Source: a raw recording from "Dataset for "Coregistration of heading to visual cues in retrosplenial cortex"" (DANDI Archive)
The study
The authors image calcium activity in mouse posterior dysgranular retrosplenial cortex, in local excitatory neurons or incoming axons, while heading relative to a cue-bearing wall changes, to ask how this cortex relates sense of heading to visual landmarks.

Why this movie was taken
It is one of many recordings and was not chosen for what it shows. An awake, head-fixed male Emx1-Cre mouse (SKKS080) expresses GCaMP6s in excitatory neurons (brighter when calcium rises with firing). A motor turns the chamber, wall and floor, around it; the wall has one black cue on noise. This is from the first rotation block, lit according to the protocol. Left: fluorescence, fixed contrast. Right: dF/F against each pixel's 25th percentile, lightly smoothed, dim pixels damped, black -16.9% to white +112.3%. Each frame averages 4 raw frames, about 0.4 s apart (10 raw frames/s assumed; file states about 20), 0 to 59.6 s. Pixels 2.18 µm; each panel about 785 µm wide. Heading starts at 223 degrees and changes little for 3 s; full turns end at 19.9 and 42.2 s. Cue position was not recorded. Sideways motion was corrected; whole-field jumps may be focus shifts. Brief events are blurred by averaging.

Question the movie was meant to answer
Does activity of individual cells vary with heading relative to the chamber, and does any pattern repeat across turns?

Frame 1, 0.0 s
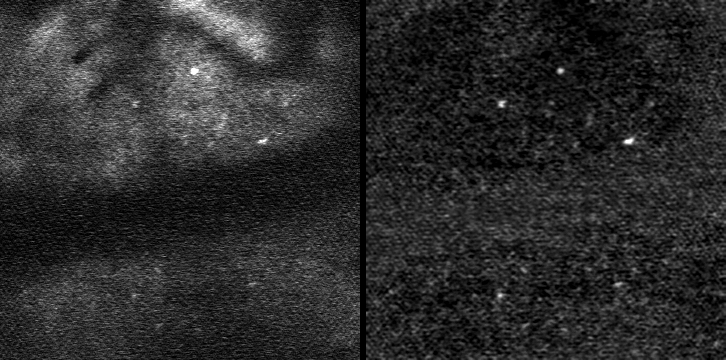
Excitatory neurons of the dysgranular retrosplenial cortex make GCaMP6s here, so each cell's fluorescence reports calcium entering as it fires. In other work, this area combines head-direction signals, arriving largely from anterior thalamus and postsubiculum, with visual input, and some of its cells fire when the head points a particular way. With the head fixed and the chamber turning, vestibular cues to a turn are largely missing. A cell that follows heading would therefore have to rely mainly on vision, perhaps with help from touch or movement of the floor. Full turns test whether a cell's response returns at the same heading.

At this moment heading is near 223 degrees and barely changing, and activity is sparse. Three compact sources on one side of the dark band stand well above their own baselines, with two weaker ones across it; their size of roughly 10–20 µm fits cell bodies. The brightest in raw fluorescence is not the largest relative rise, so it probably has high resting calcium or much indicator. The diffuse glow is probably neuropil, and the dark band probably lies beneath a large surface vessel. GCaMP6s decays slowly, so these cells may have fired before recording began, and one moment cannot show heading preference.

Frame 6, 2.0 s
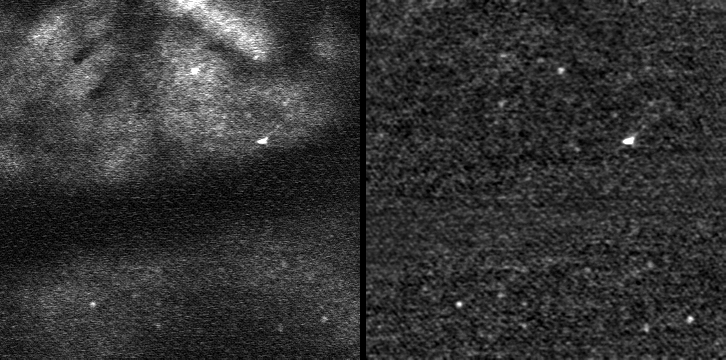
Different neurons are firing now although heading has barely changed, so this turnover cannot be put down to the turn. The cell at the edge of the dark band has brightened further and stayed high for the full 2 s. GCaMP6s would normally fade noticeably over that time, so the cell is probably still spiking and was not just decaying from earlier activity. A thin process leading away from the soma also stands out, probably a dendrite carrying calcium from back-propagating spikes, although a slight focus change could also reveal it.

The cell farther from the band faded over about 1–2 s, as expected when firing stops. The cell with high resting fluorescence dimmed, then rose again at 2.0 s. Across the band, the two early sources weakened while three others appeared from about 1.6 s. Behavioural state, visual input or spontaneous firing could drive this mix, which gives a baseline for judging responses during the turns.

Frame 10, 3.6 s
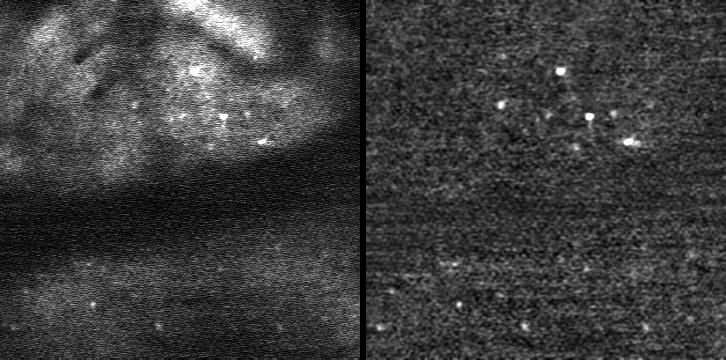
A cluster of neurons on the near side of the dark band has become active together, just as the chamber speeds up from a crawl: recorded heading is 235 degrees at 3.0 s and about 249 by 3.6 s. One cell goes from near baseline to among the strongest responses between 3.2 and 3.6 s, with a short process lit below it. So fast a rise suggests a burst of spikes, and fainter neighbours rise with it. The diffuse glow, probably neuropil, also climbs by 12–15% on both sides of the band.

Not everything waited for the turn: the high-resting cell and the one farther from the band were already climbing from about 2.0–2.8 s, and the band-edge cell never switched off. A separate soma about 20 µm from that cell now begins to brighten, widening its outline. Across the band, one cell stays active while one fades and others strengthen.

The joint onset, shared with the neuropil, could reflect visual motion, floor movement or arousal more than heading, which has moved only about 25 degrees since the start. Whether these cells fire again near this heading on later turns will help separate these explanations.

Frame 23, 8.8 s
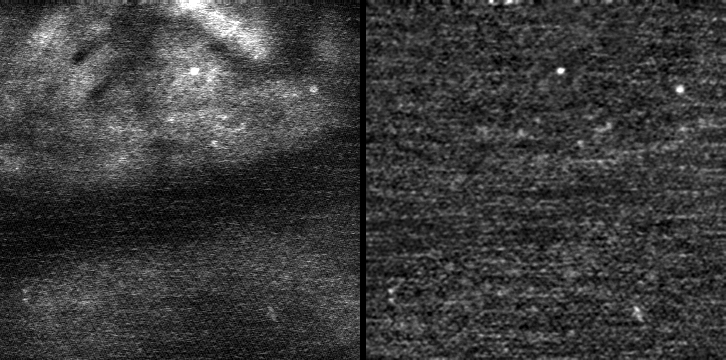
The cluster reaches its peak at 4.0–4.4 s, with about ten near-side neurons active at once and thin branching processes, probably dendrites, lit among them. It then breaks up, and neurons take turns being active as the chamber rotates. The cell that surged at 3.6 s stays strong to 6.0 s, then halves in about 1.2 s, a decline GCaMP6s would show once spiking slows or stops. Meanwhile, a cell nearer the band is strong from 5.2 to 7.2 s, and another near it peaks briefly at 7.2 s. A third, farther along the cortex, lights at 6.4 s, partly fades, then returns strongly by 8.8 s, suggesting two bouts of firing.

The soma beside the band-edge cell outlasts it, so these are two cells with different firing times. Across the band, activity almost stops at 4.8–5.6 s while the near side stays busy, so the two sides are not driven in lockstep.

The high-resting cell stays raised across about 115 degrees of recorded heading, so sharp heading tuning cannot explain its activity here. Staggered firing could reflect heading, but also spontaneous or visual drive; the next turn can test which.

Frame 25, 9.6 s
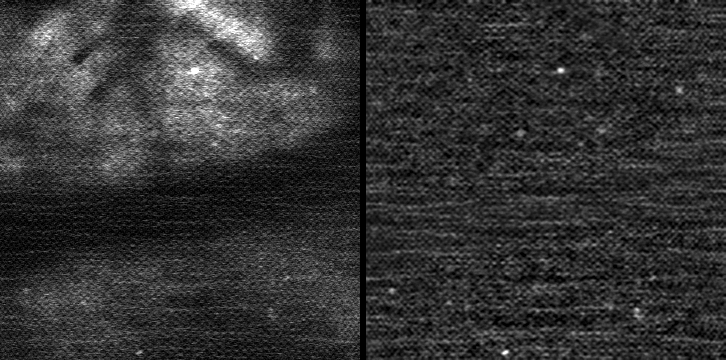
Several active neurons dim together at 9.6 s, and the cause is uncertain. The cell farther along the cortex stays strong through 9.2 s, then loses about half its response in 0.4 s. A neuron nearer the band does the same just after rising from faint to strong between 8.8 and 9.2 s, a rise consistent with a short burst of spikes. In other transgenic mice, GCaMP6s signals halve in about 0.4–0.65 s on average, with wide variation between cells [PMC4177405], so spiking that stops could account for this. The high-resting cell falls more gently. Vessel outlines keep their places and the tissue background changes by only a few percent, so no depth shift is evident, though brief movement could still trim several cells at once.

Across the band, a compact source lights at the field's edge only at 9.6 s, probably a neuron beginning to fire.

Heading advances by only about 15 degrees here, from roughly 5 to 20 degrees, so these falls and rises cannot yet mark where heading responses begin or end.

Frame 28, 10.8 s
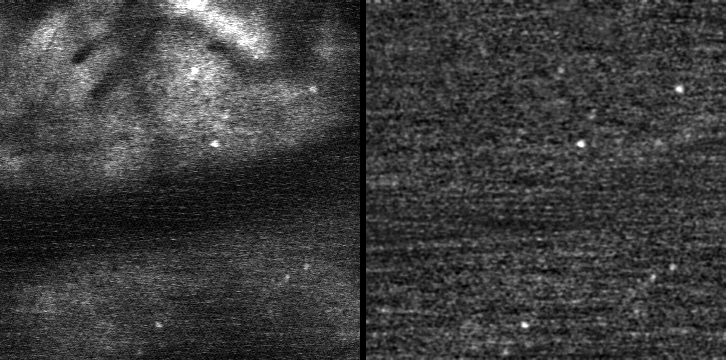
Different neurons take over every few hundred milliseconds while recorded heading moves from about 20 to 44 degrees. On the near side of the dark band, the outermost bright cell, weak at 9.6 s, climbs to a strong peak at 10.4 s and then partly dims. A neuron near the band goes from faint to strong between 10.4 and 10.8 s, consistent with a burst of spikes. Across the band, one cell is strongest at 10.0 s, another at 10.4 s, and a third appears at 10.8 s, while the field-edge source fades after 10.0 s.

The falls, about half in 0.4 s, are fast but within the range GCaMP6s can show in transgenic mice, so firing alone could produce them. The high-resting cell, raised since about 2 s, now drops to less than half its 9.2 s level by 10.8 s, with one brief rebound, so its long bout is ending. Cells rise and fall at different moments without moving sideways, which a single common shift would not easily explain. Such brief responses need repeating at the same heading before they suggest tuning.

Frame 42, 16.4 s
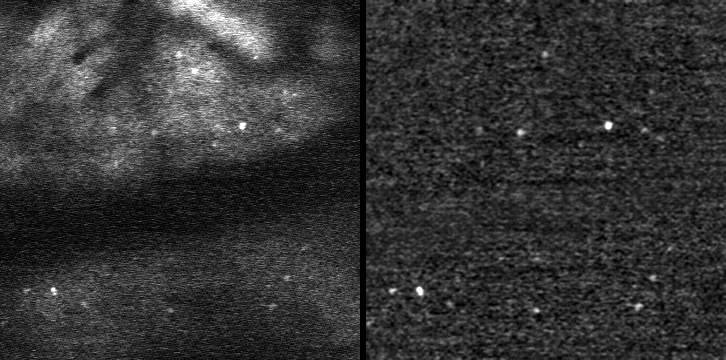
Two cells near the dark band stay engaged over a longer stretch of the turn, and a larger near-side group joins them at 14.0–16.0 s. The cell bright at 10.8 s is strong again at 12.8, 13.6 and 15.6 s and faint by 16.4 s. The other, about 70 µm away, rises from weak at 11.6 s to strong at 12.8 s and is strongest at 16.4 s. Each bout covers about 100 degrees of recorded heading, which would suit broad heading tuning, a slowly passing visual feature or sustained excitability.

Both cells dip near 14.4 s and recover, but three other near-side somata are strong or still rising then, so pauses in firing explain the dip at least as well as a common movement.

Elsewhere responses are shorter. The outermost cell stays strong from 10.0 to 12.4 s and fades by 13.6 s. A soma close to the band lights with a thin process, probably a dendrite, at 13.6 s (about 103 degrees) and is lost by 15.6 s. Across the band, two cells become active from about 14 s, and another switches on abruptly at 16.4 s, near 166 degrees. The first turn is still incomplete, so none of this has yet been tested by repetition.

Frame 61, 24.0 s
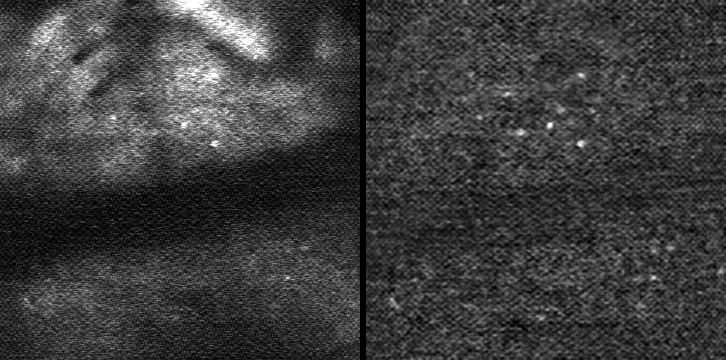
The near side of the dark band falls nearly quiet as the first turn ends, then a largely different group of neurons takes over while the chamber keeps turning. The cell strongest at 16.4 s fades through 18.8 s and is lost by 20.0 s, a decline slow enough for GCaMP6s clearing after spiking slows. Another cell is lit at 18.4–20.4 s, with a thin line above it that may be a dendrite. Across the band, the cell that switched on at 16.4 s decays over about 4 s, and another stays strong from 17.6 to 21.6 s, so the lull is not field-wide.

From 21.6 s, between about 255 and 292 degrees, several near-side cells become active. One close to the band is strong, with dips, to 24.0 s, suggesting continued spiking. Another, active from about 7 to 18 s, returns at 22.8 s, roughly 105 degrees past the heading where it was active at 16.4 s, which argues against a single narrow heading preference.

A near-side group was also active at these headings at 3.6–5.2 s, but only the cell close to the band takes clear part in both, so the heading range recurs more than the cells do.

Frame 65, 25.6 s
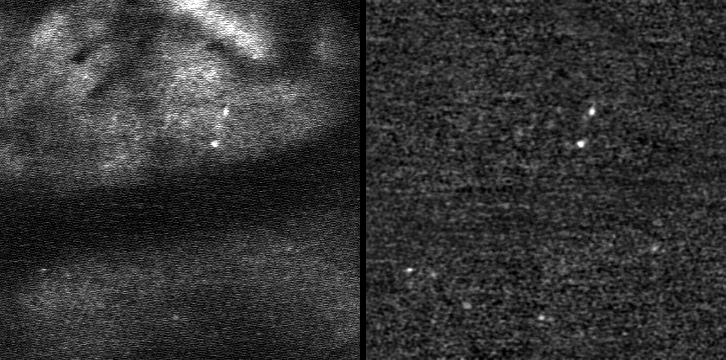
The group of neurons active at 24.0 s gives way to just two strong cells on the near side of the dark band as heading moves from about 292 to 321 degrees. The cell close to the band, which had been active through the previous 3 s, stays strong to 25.6 s apart from one dip at 24.4 s. The dip is about a third of its signal, which a short pause between two bursts could give, although brief movement cannot be excluded. A short side process shows beside it at 24.8–25.2 s, perhaps a dendrite. Farther from the band, a barely visible cell surges between 24.8 and 25.2 s, consistent with a burst of spikes. Its neighbours fade together over about 1.2 s, plausible for calcium clearing after spiking slows.

Across the band, one cell persists while others turn over.

The chamber has been turning steadily since the first turn closed at 19.9 s, so the changing membership here accompanies changing heading and visual motion. The surging cell was silent at this heading in the first turn, near 6.3 s, so it gives no sign of repetition.

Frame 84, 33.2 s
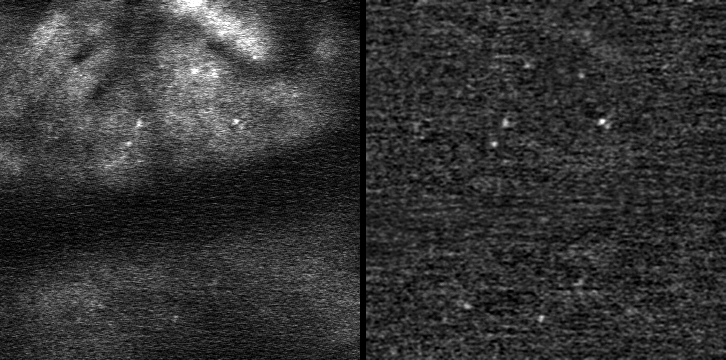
Neurons near the dark band fire in repeated bouts as the second turn passes from about 327 through 0 to 64 degrees. The pair active at 25.6 s weakens by 26.8 s while another cell, farther along the cortex, becomes strong. That cell is faint at 28.0 s, moderate at 29.6 s, lost by 30.8 s and back at 33.2 s. Its bouts are spread over about 95 degrees, so one narrow heading preference fits poorly. The near side is almost silent between them, at 28.0–28.8 s, close to 0 degrees.

Two touching sources about 13 µm apart trade places: one leads at 28.0 s, its neighbour rises to the strongest response at 30.8 s, and the first leads again at 33.2 s. Their peaks sit at separate, fixed spots, so they are probably two cells with different firing times.

Across the band, two cells active at 25.6 s vanish by 28.0 s, and both are active again at 32.0–33.2 s.

These headings were last passed at about 6.6–11.5 s. The repeatedly active cell and the leading member of the pair were silent then, while other near-side cells were firing, so this part of the sequence does not repeat.

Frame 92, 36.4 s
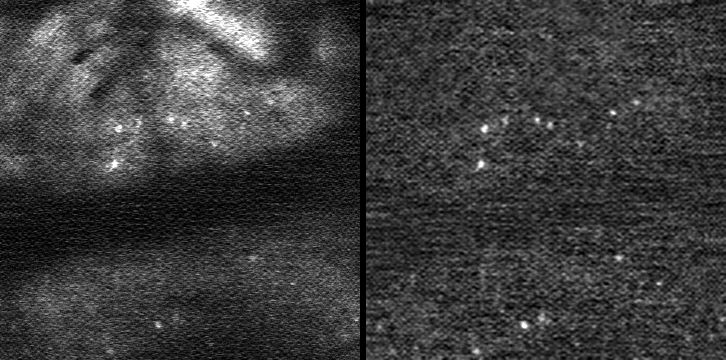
Neurons on the near side of the dark band pass through a near-lull, then a larger, mostly different group becomes active at about 110–125 degrees. The leading source of the touching pair stays strong to 33.6 s and halves in about 0.8 s, in keeping with GCaMP6s clearing once firing stops. Another cell peaks at 33.6–34.0 s and declines more gradually.

A soma close to the band then rises from undetected at 34.4 s to strong at 35.2 s and stays strong, suggesting continued spiking. By 36.0 s a thin process extends from it, probably a dendrite. About eight near-side cells are active by 36.0–36.4 s, one of them surging at 36.4 s, and the diffuse glow rises by 12–17% on both sides of the band. Across the band, more cells appear and one of two neighbours overtakes the other, so a shared arousal or visual input is possible.

The recorded heading at 36.0 s was last passed near 14.1 s. The soma with the process sits in the same place as the one that lit with a process at 13.6–15.2 s, so the same cell probably fired at this heading on both turns. It also fired at 30.0–31.2 s, near 20 degrees, so its preference is not exclusive.

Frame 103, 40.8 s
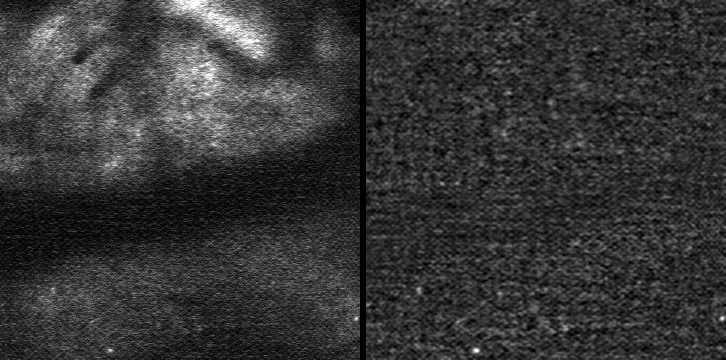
Neurons on both sides of the dark band are busy from about 125 to 190 degrees, and then the near side falls almost silent near 208 degrees. The soma close to the band peaks at 37.2 s, remains active through 39.2 s, is weak by 40.0 s and lost by 40.8 s. Another cell surges between 37.2 and 37.6 s, consistent with a burst of spikes, then fades over about 2 s as GCaMP6s would once spiking slows.

Across the band comes the clearest candidate for repetition in single cells. A soma silent since the first turn switches on between 38.0 and 38.4 s at about 166 degrees, the heading at which it switched on at 16.4 s, and it decays over a similar 2–4 s. A source at the field's edge fires at 37.2–39.6 s after firing at 13.6–17.2 s, a partly overlapping range. Two passes make heading or a visual feature at that heading plausible, though chance remains possible.

The band soma's match is looser: its bout runs from about 86 to 200 degrees here but only from 103 to 139 degrees in the first turn. The near-side lull also falls in a similar range to the one at 18.8–20.4 s. Other cells across the band stay active through it.

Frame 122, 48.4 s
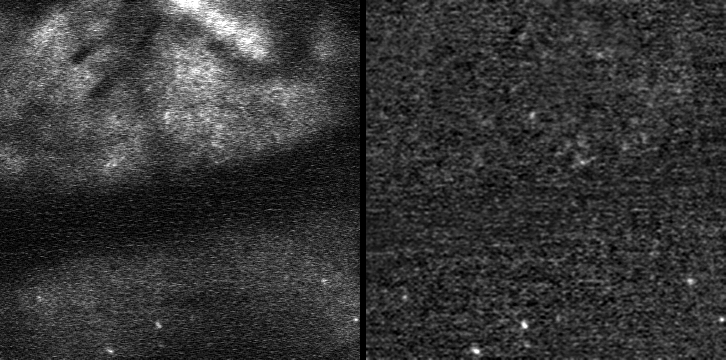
Near-side neurons come back after the lull while the chamber keeps turning into its third turn, from about 212 to 327 degrees. The high-resting cell is active at 42.0 s, faint at 43.2 s and strong again at 44.8 s alongside another soma. The soma close to the band that fired at 37.2 s, barely detectable at 44.8 s, is very strong by 46.0 s with a short process, probably a dendrite, consistent with a burst of spikes. It halves over roughly 1 s, as GCaMP6s clearing allows. Only faint sources remain at 48.4 s.

Across the band, one soma stays active throughout and another from 42.0 s onward. Two neighbours alternate at 43.2, 44.8 and 46.0 s, too far apart to be one cell.

A near-side group was also active at these headings, about 255–295 degrees, at 21.6–24.0 s and around 3.6–5.2 s. Most members differ: one near-band cell responds in all three passes, and the high-resting cell in two. The soma that peaks at 46.0 s was silent at this heading both times before, and it fired near 20 and 90–200 degrees. The population may be easier to recruit in this heading range, but this soma's firing does not follow heading alone.

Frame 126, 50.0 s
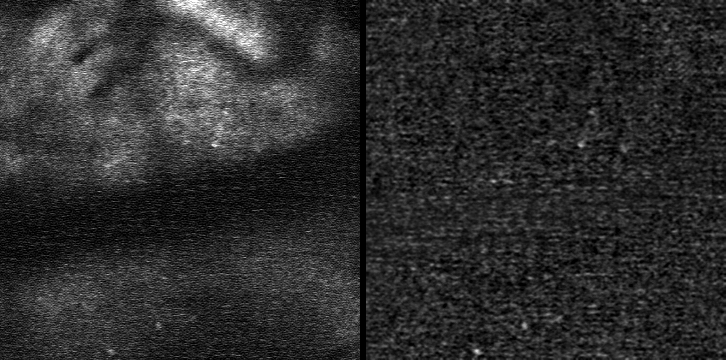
Activity across the band now ebbs as well, leaving both sides of the field quiet as heading moves from about 335 to 353 degrees. Two somata there, strong at 48.4–48.8 s, weaken over the next 1.5 s, as expected for GCaMP6s clearing after spiking slows. The field-edge source and another soma fall below detection by about 49.6 s, each shrinking over 0.8–1.2 s, which firing that has stopped could also give. The tissue background barely changes, so a general dimming is unlikely.

On the near side, one neuron close to the band is faint at 48.8 s, then rises modestly by 49.6 s and persists at 50.0 s, so that side is not wholly silent.

The second turn also had a near-side lull at this heading, at 28.0–28.8 s, when most cells across the band were quiet too. The first pass, at about 8 s, was different: six or seven near-side cells were firing, so the quiet is not fixed to this heading. That first pass came soon after the motor started, when activity was generally higher, so a fading start-up response could be what differs.

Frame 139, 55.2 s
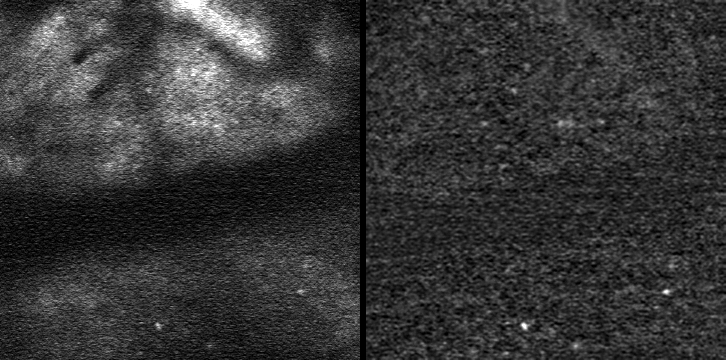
Both sides recover from the lull as neurons fire in staggered bouts in the third turn. Heading creeps only from about 6 to 9 degrees between 51.0 and 52.5 s, then moves on to about 56 degrees. On the near side, the high-resting cell brightens by 50.8 s and fades after 51.6 s. An adjacent pair and a soma near the band switch on at 52.4 s, while heading is almost still; the soma peaks at 53.6 s and all dim by 54.4 s. Another cell is strong at 54.0–54.4 s.

Across the band, one soma surges from 50.8 to 51.2 s and declines over about 3 s, consistent with GCaMP6s clearing after a burst, perhaps with some continued firing. A separate cell about 50 µm away becomes active at 54.4 s, and the soma faint at 50.0 s returns strongly by 55.2 s.

The same headings were passed at about 29.7–32.8 s, but the touching pair active then lies about 60 µm from the pair active now and stays quiet. The soma that surged was silent then too. One near-side cell fires weakly near 51 degrees on both passes, a modest exception, so most of this activity does not repeat.

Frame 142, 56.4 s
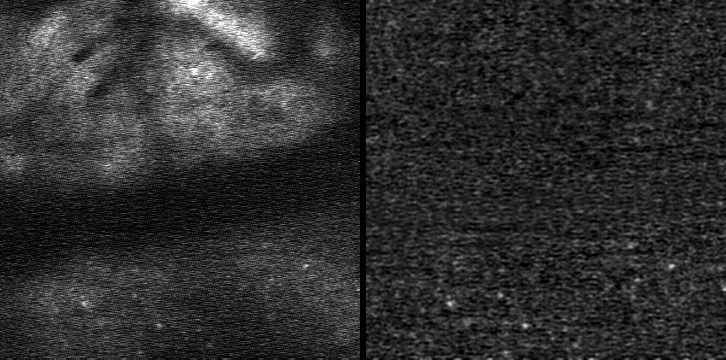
The near side of the dark band falls nearly quiet at about 62–77 degrees, while neurons across it keep handing activity over. Near the band, the faint sources at 55.2 s fade. Farther along, one cell lights modestly with a thin process, probably a dendrite, at 55.6–56.0 s, but little remains by 56.4 s. The high-resting cell is bright in raw fluorescence at 56.0 s yet barely above baseline, so it need not have fired strongly.

Across the band, one soma dims over 0.8 s as a neighbour about 55 µm away rises to a peak at 56.0 s. The neighbour is the soma that surged at 51.2 s, firing again about 65 degrees later. Another soma declines more gradually, as calcium clearance would allow, and a further one lights by 56.4 s.

Recorded heading matches this near-side quiet to 33.3–34.0 s, when a few near-side cells were active before thinning out, and to about 12 s in the first turn, when some six were. Low near-side activity is therefore not a consistent feature of this heading.

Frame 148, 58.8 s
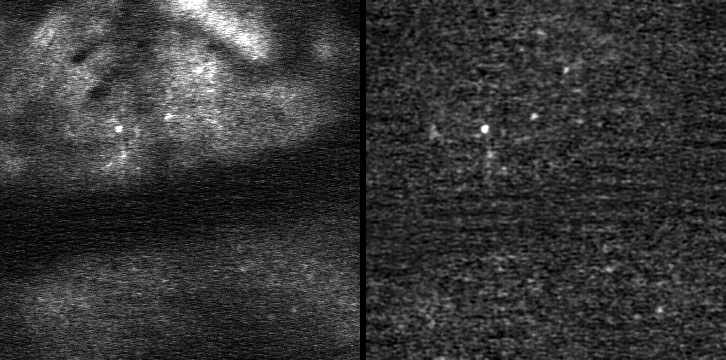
Neurons on the near side of the dark band become active again after the lull, while the earlier handover across it subsides. Two near-side somata light briefly from 57.6 s. One member of a touching pair then climbs from faint at 58.0 s to the strongest response at 58.8 s, consistent with a burst of spikes. A thin process extends below it toward the band, probably a dendrite. A source beside the high-resting cell peaks at 58.4 s, and another soma strengthens by 58.8 s. The diffuse glow rises on both sides as they fire, as it did when earlier groups formed, so a shared input is possible.

Across the band, one soma peaks at 57.2 s and fades over about 1.5 s, as GCaMP6s clearance allows; another lights at 58.4 s.

Heading is close to 115 degrees, last passed at 36.0 and 14.2 s. The strongest soma occupies the same spot as the cell that surged at 36.4 s, so it probably fired near this heading on two passes. On the first, its touching neighbour about 13 µm away fired instead, near 14.8 s. The soma that fired with a process in both earlier passes is silent now. The heading range recruits near-side cells each time, but no single cell is shown to respond on all three.

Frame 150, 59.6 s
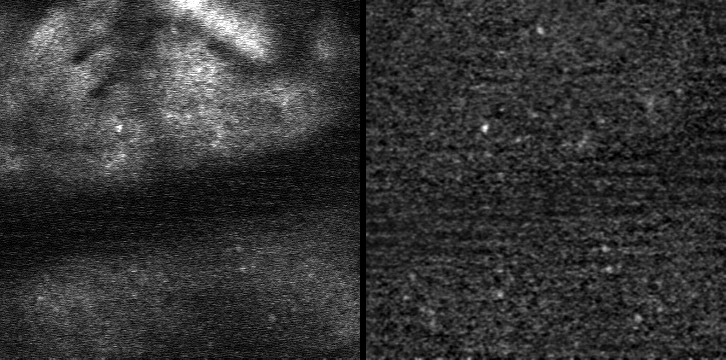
The near-side group disbands soon after it formed, and activity shifts to other neurons. The touching-pair soma, strongest at 58.8 s, shrinks and dims over about 0.8 s but stays the clearest near-side response, plausibly because its burst has ended and calcium is clearing. Its probable dendrite is almost gone by 59.2 s; thin processes often clear calcium faster than somata. Two other near-side somata fade equally fast, while the soma farthest from the band strengthens to a peak at 59.2 s and persists. The diffuse glow peaks at 59.2 s and then eases with the group, as neuropil sharing the same input would.

Across the band, one soma fades as another about 50 µm away strengthens, and two neighbours are active by 59.6 s.

The last recorded heading is 115 degrees at 58.5 s. The soma's peak at 36.4 s was also short, fading within about 0.8 s, so a brief response near 115–125 degrees on two passes stays plausible. The third turn is unfinished and two responses are few, so heading tuning is possible but unproven.

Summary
Excitatory neurons in this retrosplenial cortex report firing through calcium entry into GCaMP6s. In other work, this area combines head-direction and visual signals. Here activity was sparse and moved between neurons, usually in bouts of one to a few seconds. Cells were already firing before the turn (0–2.0 s). A near-side group formed as the motor sped up (3.6 s) and peaked at 4.0–4.4 s, the largest of the movie, with the diffuse glow rising on both sides. Further near-side groups were active at 14.0–16.0, 21.6–24.8, 36.0–38.8, 44.0–46.4 and 58.4–58.8 s. The near side was almost silent around 20.0, 28.4, 40.8–43.2 and 56.4 s, while cells across the dark band often stayed active; both sides were quiet near 50.4 s. Slow fades, and most falls of about half in 0.4 s, fit GCaMP6s clearing in transgenic mice [PMC4177405]. Vessels and tissue pattern stayed steady, so no large depth shift is evident, though brief movement may shape some single-frame dips. The high-resting cell stays brighter than its surroundings even when quiet, so high resting calcium or much indicator remains likely.

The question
The movie answers this only partly. The chamber turned without a pause after 3 s, apart from slow stretches, so heading can be matched across passes. The best single-cell repeat is a soma across the band that switched on at about 166 degrees on both turns (16.4 and 38.4 s). A field-edge source (13.6–17.2, 37.2–39.6 s) repeats more loosely. One touching-pair soma fired near 115–125 degrees at 36.4 and 58.8 s, and a near-band soma with a dendrite fired near 103–139 degrees on two turns but also near 20 and 288 degrees. Most other cells did not repeat: the same heading usually recruited different neurons. Taking all cells together, activity one full turn apart was no more alike than activity at many other separations. The same comparison in another recording of this mouse, with more turns, showed clear recurrence every turn, so the cortex can show the pattern and this recording shows it weakly. Fewer than three turns, one of them unfinished, cannot establish tuning.

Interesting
1. Neurons on the two sides of the dark band can be active separately (4.8–5.6, 20.0, 40.8 s), and the numbers active on each side were uncorrelated. The band might be the midline sinus between hemispheres, which would mean partly independent drive. I am fairly sure of the separation, but the anatomy is a guess. A vessel map and correlations within and across sides over longer recordings would test it.

2. The number of active near-side neurons recurred across turns better than their identity did: high near 115–165 and 250–295 degrees, low near 205–230 degrees after the start. The turn-to-turn correlation was about 0.6, and about 4% of time-shifted versions matched it; it was also about 0.5 half a turn apart. The cue may raise general excitability as it enters each side of view. My confidence is low to moderate. Knowing the cue position, removing the cue, and recording pupil and movement would test it.

3. Touching sources exchange dominance (28.0, 30.8, 33.2 s), and at about 115–130 degrees one member of another pair fired on the first turn and its neighbour on the next two passes (14.8, 36.4, 58.8 s). Neighbours may receive different inputs, so nearby cells need not share tuning. My confidence is moderate that they are separate cells, because each keeps its own place. Higher magnification, a structural marker in a second channel and separate traces over many turns would test it.

